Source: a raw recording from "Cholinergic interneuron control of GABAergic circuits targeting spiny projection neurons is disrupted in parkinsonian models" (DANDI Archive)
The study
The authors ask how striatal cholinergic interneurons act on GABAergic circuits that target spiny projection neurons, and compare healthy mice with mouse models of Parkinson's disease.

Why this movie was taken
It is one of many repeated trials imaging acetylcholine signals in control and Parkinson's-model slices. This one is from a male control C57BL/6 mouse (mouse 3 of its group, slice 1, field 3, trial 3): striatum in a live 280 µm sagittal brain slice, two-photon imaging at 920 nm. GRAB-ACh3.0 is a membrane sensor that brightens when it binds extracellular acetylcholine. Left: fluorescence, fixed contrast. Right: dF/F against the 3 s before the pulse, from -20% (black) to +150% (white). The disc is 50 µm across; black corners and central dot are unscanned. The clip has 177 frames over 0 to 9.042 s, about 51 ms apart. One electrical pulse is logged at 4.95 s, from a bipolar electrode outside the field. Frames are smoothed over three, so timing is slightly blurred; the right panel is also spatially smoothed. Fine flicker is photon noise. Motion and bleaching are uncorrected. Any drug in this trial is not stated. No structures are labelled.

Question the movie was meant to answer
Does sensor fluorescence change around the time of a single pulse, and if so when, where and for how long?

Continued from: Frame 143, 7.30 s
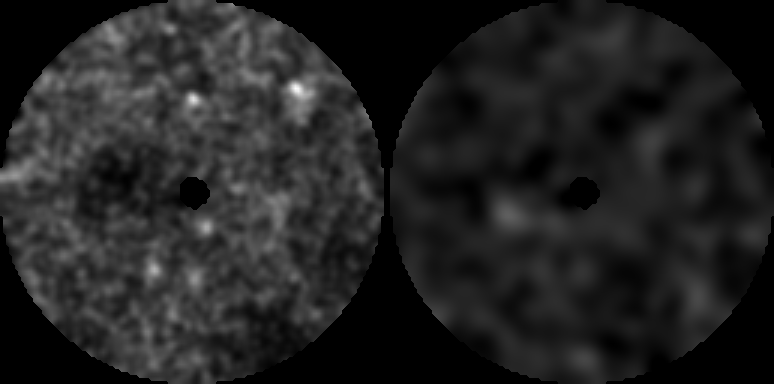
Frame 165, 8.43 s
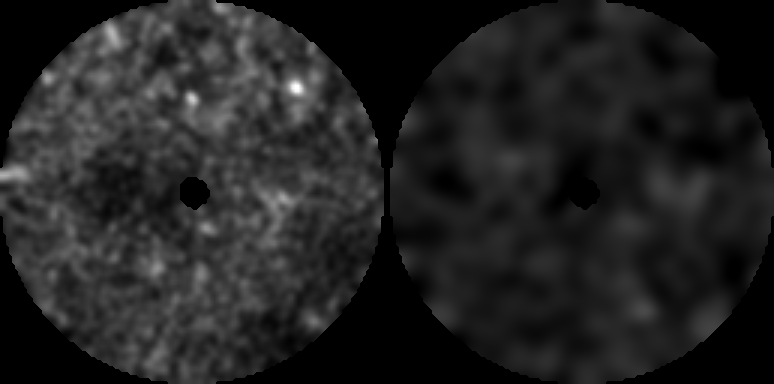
Extracellular acetylcholine remains at its resting level in this striatal patch to about 3.5 s after the pulse, with no delayed release and no shared fall that stands out from slow drift. GRAB-ACh3.0 stays near baseline across the neuropil. The patch beside the sensor-poor area at 7.30 s is gone by 7.50 s without spreading, which strengthens the case for noise, and the dip at the rim at 8.43 s is small and newly formed, so noise explains it better than a local fall in acetylcholine.

The cholinergic axons therefore answered the pulse with one transient lasting about a second at the sensor, and probably much less in free transmitter. GABAergic interneurons excited through nicotinic receptors could keep inhibiting spiny projection neurons after acetylcholine is gone, but this sensor cannot show that.

The field now sits about 1-2% below the pre-pulse reference and some 5-6% below the first second of the recording. That continues the slow loss seen before the pulse, so it is probably mild bleaching and not a lasting change in tone. The edge streak and brightest compact spot stay in place, so the tissue has not drifted.

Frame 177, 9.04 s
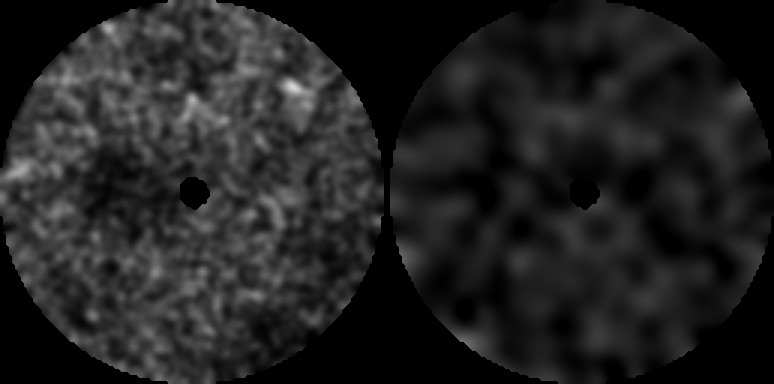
Extracellular acetylcholine is still at rest in this striatal patch about 4.1 s after the pulse, with no late release and no shared fall. Small GRAB-ACh3.0 gains beside the dim patch at 8.73-8.84 s fade by 8.94 s, as expected of a noisy ratio in sensor-poor tissue. The coarser mottling at 9.04 s mixes gains and dips, probably because the clip's last frame has fewer neighbours to average.

Over the recording, the cholinergic axons therefore gave one detectable field-wide response: a near-synchronous rise starting around the pulse, peaking within about 0.1 s, then decaying nearly exponentially with a time constant of about 0.22 s and gone by about 1.2 s. Brief release, hydrolysis by acetylcholinesterase and sensor unbinding would together produce this shape. One local brightening near 1 s could have been a small spontaneous release or noise. One trial cannot show whether nicotinic or muscarinic receptors shaped the release, whether GABAergic interneurons responded, or how the Parkinson's-model tissue differs.

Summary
Striatal cholinergic axons form a dense mesh that releases acetylcholine into the neuropil, where acetylcholinesterase rapidly breaks it down. For the first 4.83 s the tissue rested, with no field-wide GRAB-ACh3.0 event and only one ambiguous local brightening near 1 s. Around the 4.95 s pulse, acetylcholine rose almost together across the field. The sensor began to brighten at 4.88 s, early because of frame smoothing. The field averaged about 90% above baseline at its 5.03 s peak, with much of the neuropil at 65-125%, and was falling by 5.09 s. The decay was close to a single exponential with a time constant of about 0.22 s: below half its peak by 5.24 s, about 15% by 5.45 s, and near rest by 6.0-6.2 s. It stayed there to 9.04 s, with no second release or clear shared undershoot. The shape fits one synchronous burst, probably from directly excited axons, followed by hydrolysis and sensor unbinding. Free acetylcholine was probably raised more briefly than the sensor signal.

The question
Yes, clearly. Apart from a slow loss of about 1% per second, probably bleaching, fluorescence is flat through 4.83 s, rises from 4.88 to 5.03 s, declines from 5.09 s and is back near baseline by about 6.0-6.2 s. The response fills nearly the whole disc, centre and rim. It is weaker in a soma-sized profile at the disc edge (about 45% in plain fluorescence), in the core of the dim patch (about 55%), and in one small bright outer spot (about 10%). The centre leads the rim by about a frame, which scan order can explain. Five other trials from this study, in other fields and mice, also rise at this time, centre first, so the rise is tied to the pulse. The movie answers only partly on exact onset, because smoothing puts the first rise before the logged pulse, and on how long acetylcholine itself lasted.

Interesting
1. Bright spots do not all respond alike. The brightest outer spot is nearly three times as bright as neuropil at rest but rises only about 10%, so it is probably autofluorescent or holds sensor that acetylcholine cannot reach. A spot near the centre roughly doubles, as sensor-rich membrane should. Moderately sure. Test with emission spectra, unlabelled tissue and saturating acetylcholine.

2. What sets the decay is open. Four other control trials decay slightly faster (about 0.16-0.20 s) and one Parkinson's-model trial more slowly (about 0.29 s), and in other striatal slices a drug that inhibits acetylcholinesterase prolonged this sensor's decay (PMC13449880). Clearance may therefore matter as well as unbinding. Low confidence from so few trials. Test by averaging trials with and without an acetylcholinesterase inhibitor.

3. Spontaneous release may be local. A 5-6 µm spot brightened by about 20-35% for 0.35 s near 1 s, the strongest local fluctuation here but only modestly above chance. Large shared spontaneous events are fairly surely absent; an undershoot of 1-2% would be hidden by bleaching. Test with cell-attached recordings during imaging, and a muscarinic antagonist to reveal sensor bound at rest.

